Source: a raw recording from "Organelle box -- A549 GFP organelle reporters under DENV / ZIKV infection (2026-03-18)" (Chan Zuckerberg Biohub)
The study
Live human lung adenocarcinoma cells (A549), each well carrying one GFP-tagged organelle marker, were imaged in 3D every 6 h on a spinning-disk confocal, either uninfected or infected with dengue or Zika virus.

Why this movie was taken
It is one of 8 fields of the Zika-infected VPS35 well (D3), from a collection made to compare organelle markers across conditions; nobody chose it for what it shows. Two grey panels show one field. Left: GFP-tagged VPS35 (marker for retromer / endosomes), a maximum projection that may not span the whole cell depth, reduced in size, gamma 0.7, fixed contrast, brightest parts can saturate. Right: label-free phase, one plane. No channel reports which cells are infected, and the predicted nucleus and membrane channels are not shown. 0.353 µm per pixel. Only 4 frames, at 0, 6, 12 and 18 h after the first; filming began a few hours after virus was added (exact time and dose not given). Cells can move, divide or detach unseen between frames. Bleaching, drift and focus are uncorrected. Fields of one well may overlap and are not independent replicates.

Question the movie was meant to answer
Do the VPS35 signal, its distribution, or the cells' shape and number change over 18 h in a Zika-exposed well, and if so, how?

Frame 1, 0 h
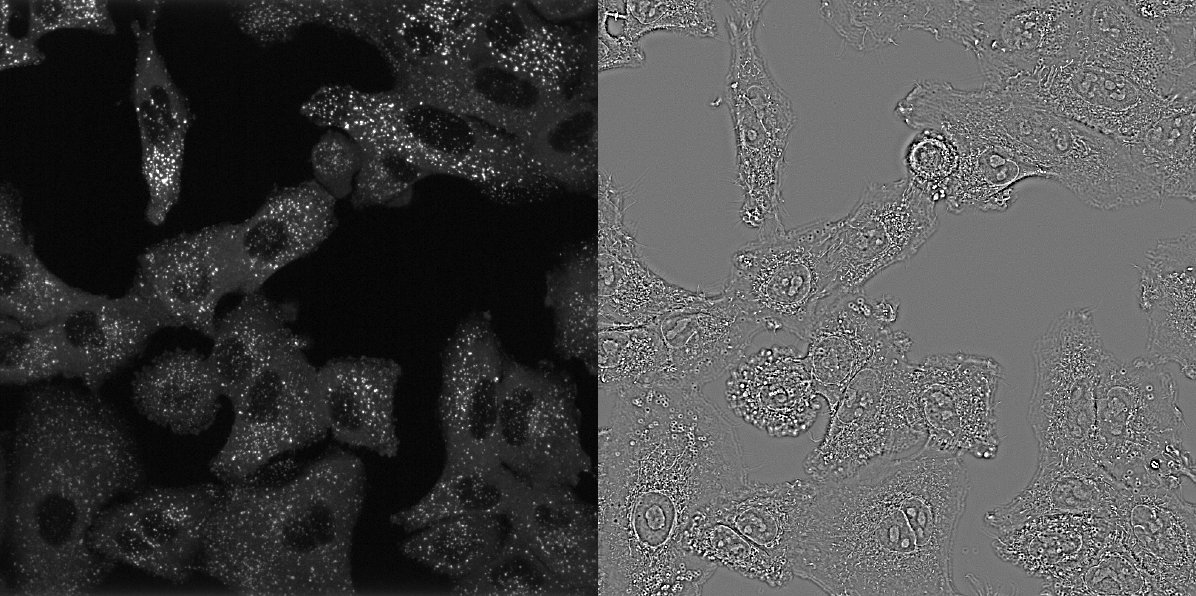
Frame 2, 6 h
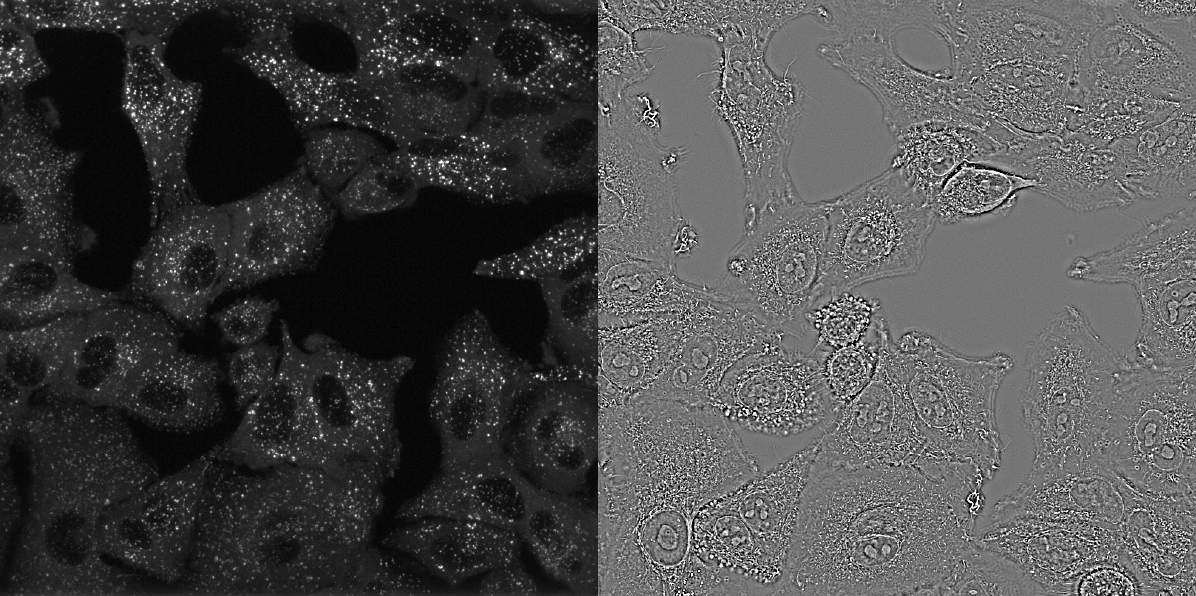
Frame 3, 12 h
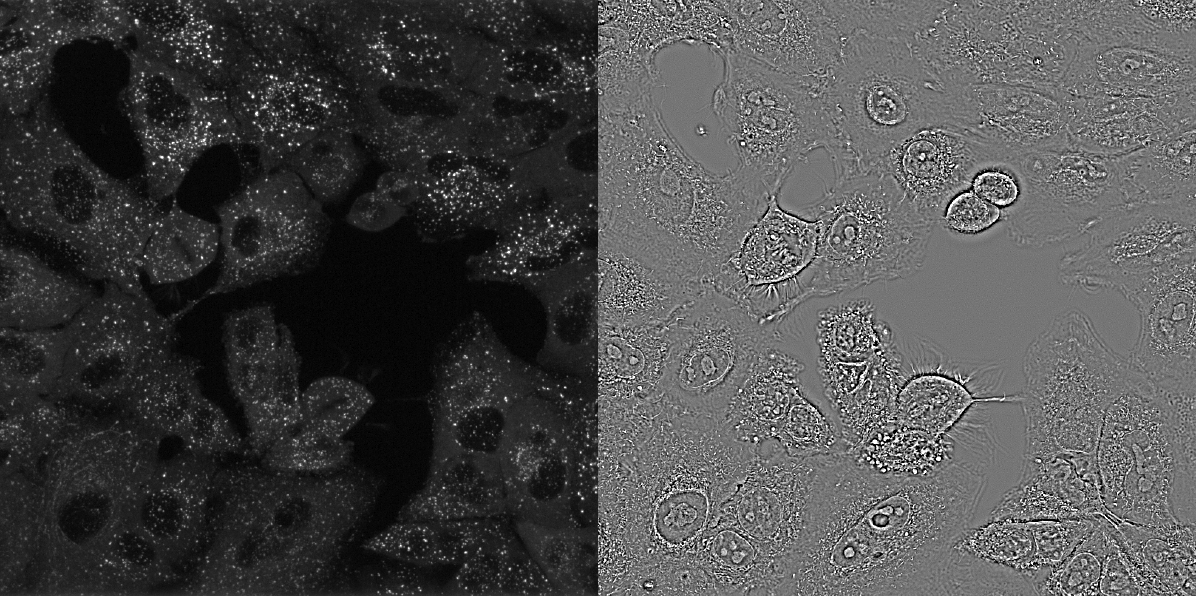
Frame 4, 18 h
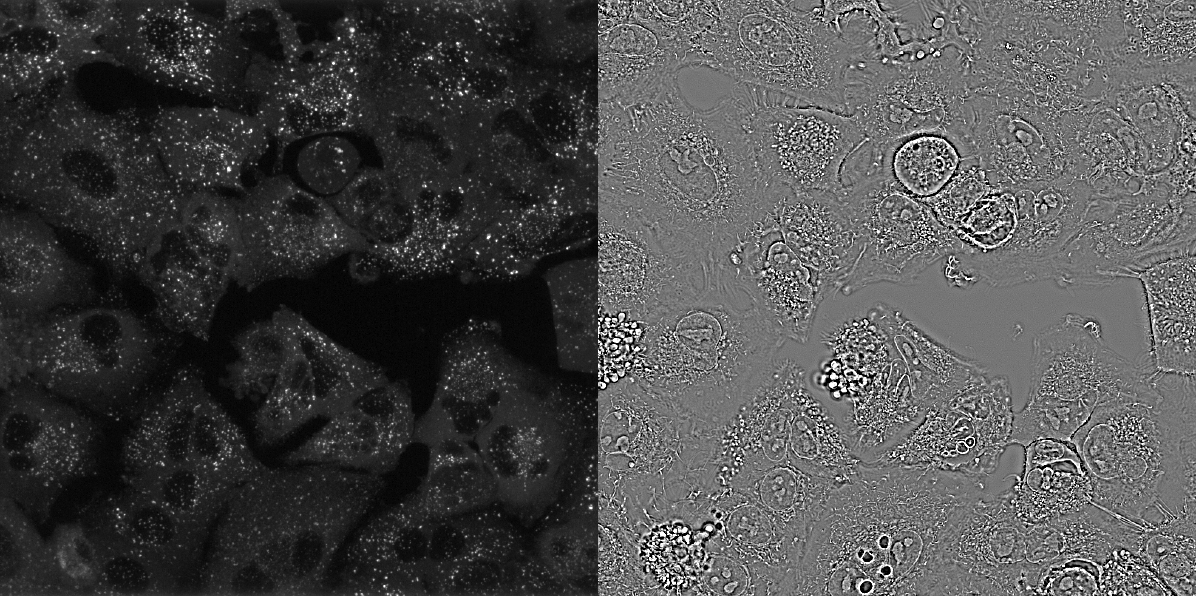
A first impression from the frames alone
VPS35 goes from fine puncta to curved lines sweeping around the nucleus in one cell. Frames: this cell has a low, fine-punctate VPS35 pattern at 0 and 6 h, and at 12 h it also carries fine curved lines around the nucleus. Neighbours keep puncta only. The phase ring around its nucleus is already present at 0 h, so the nuclear halo precedes the lines. Known: retromer coats endosomal tubules, and Zika can reorganise microtubules and intermediate filaments near the nucleus. Inference: the lines could be long, stalled recycling tubules, or soluble VPS35 caught along or excluded between filament bundles. Stalled tubules would mean a failure of scission rather than a loss of retromer. The lines appear in one cell and one frame, so frequency is unknown.

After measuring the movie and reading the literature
Retromer signal forms curved threads in one cell
In one large cell, in one of four frames of a Zika-exposed field, a protein that normally marks small sorting compartments as dots also appears as long, curving and partly branching threads near the nucleus; what the threads are, and whether the virus has anything to do with them, was not tested.

What could not be tested comes first. No channel shows infection, microtubules or tubule proteins, the z-stack is not available, and frames are 6 h apart. Cause and mechanism are therefore open, and automatic measures gave no between-condition support.

Retromer normally appears as dots on endosomes and acts on short tubular carriers. The first reader saw one broad cell change from dots to curved lines. That is there: 1 cell, in 1 of 22 non-black frames from the main and five opened movies. At 0 and 6 h it has only dots. At 12 h it has several continuous curved strands and one branched strand 18 µm long, 20 grey levels above a background of 34. Endpoints were chosen by eye, so that contrast is flattering. The best continuous path in the cell rises from 1.15 and 1.02 to 1.52, but the fraction of strong paths falls from 0.24 and 0.16 to 0.13. Order round the nucleus rises only to rank 27 of 294 nucleus segmentations. The visible strands are real, yet few.

Could processing have made them? Phase shows no fold along the two outer strands; the perinuclear strand is unsettled and one arc may be the nuclear rim. A maximum projection can line up dots from different depths, and a shifted depth range could reveal strands hidden before. Unchanged frame sharpness and round puncta in neighbours make this less likely without excluding it.

No comparable array was seen in 0 of 5 opened movies. Single short lines appear in another Zika field and an uninfected field, so short lines are not special to Zika. Every detector was swamped by dense dots, and uninfected frames often scored higher. Rarity therefore rests on eye inspection.

The most likely reading is VPS35-carrying endosomal tubules in an unusually flat, dim cell, about 55%. Vesicles lined up on filaments are the main rival; Zika is known to form filament cages. Stalled scission cannot be judged from one time point. At 18 h the cell is not identifiable and a small blebbed cell lies near its place; if it is the same cell, stress or dying is at least as good a cause as virus.

The nearest opened paper shows starvation lengthening SNX1 tubules in live cells. Failed fission does likewise. What is left as new is one sighting with VPS35 in a Zika-exposed well. No paper accompanies the record, and searches found no report of VPS35 lines in Zika infection.

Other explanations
1. Separate VPS35 vesicles, or weakly bound VPS35, lined up on microtubule or intermediate-filament bundles (about 22%). For: several faint strands run roughly parallel round the nucleus; Zika is reported to form vimentin and microtubule cages. Against: the brightest strand is continuous and branches; a review calls a retromer-trimer link to motors unlikely. Test needed: tubulin and vimentin co-imaging; not possible here.
2. Fold, cell edge or neighbour overlap in the projection (about 10%). For: the monolayer has closed round the cell by 12 h and the upper strand is near its border; phase is one plane only. Against: no phase edge on the outer strands.
3. Projection depth, focus or display (about 10%). For: a maximum projection can put dots from different depths into one line, and a shifted depth range could reveal strands hidden earlier; gamma 0.7 lifts faint signal. Against: continuous contrast along strands, neighbours in the same frame keep round puncta, frame sharpness unchanged.
4. Stray cell with another marker such as MAP4 (about 3%). Against: ordinary VPS35-like puncta at 0 and 6 h.
Cause is a separate question. General stress or pre-death change is at least as plausible as virus: a shrunken cell lies near the site 6 h later, and SNX1 tubules lengthen within minutes of starvation without virus. Cell fate was not tracked.

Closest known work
Nearest opened: PMC9806675 (passages read): starvation raises number and length of SNX1-GFP endosomal tubules in live cells. Same: puncta giving way to longer tubules in living cells. Differs: SNX1, HeLa and MEF cells, starvation, no virus, no perinuclear array. Left as new: only the sight of a VPS35 array in one A549 cell of a Zika-exposed well.
PMC5179261 (passages read): spastin or IST1 loss lengthens SNX1 tubules. Same candidate structure; different cause and marker.
PMC5412567 (passages read; abstract): failed endosomal tubule fission; passages read show no VPS35 lines.
PMC8247582 (passages read): review of retromer and tubular carriers; no infection.
PMC11891074 (passages read): review of Zika and dengue vimentin cages and a Zika microtubule cage; no VPS35.
Not opened, search abstract only: PMC10766649 (flavivirus cytoskeleton and SUN2); PMC3091875 (fission of tubular endosomes).
Searches for Zika or flavivirus with VPS35 returned no direct report.

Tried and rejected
All went against, or failed to support, a countable effect. Oriented line filter: dominated by puncta chains and edges. Puncta-clipped version (a check returned nothing): main array only the 13th-ranked patch (162; the top, 206, is an uninfected patch), and frame totals no higher in Zika. Hessian-ridge skeletons: missed the visible array; the main 12 h frame scored 211 against 226 and 225 at 0 and 6 h. Tangential order: main cell rank 27 of 294; the top value, 0.18, is in the folder thought to be uninfected2_5; group means Zika 0.014, uninfected 0.020, dengue 0.038. Path continuity: best strand rises in the cell, but the fraction above 0.8 falls, the main-frame 12 h mean (0.819) is below 0 and 6 h (0.846, 0.841), and several uninfected frames score higher. Fold hypothesis: checked against phase, not supported on the outer strands, unsettled on the perinuclear one. One frame (other4, 0 h) was not viewed.

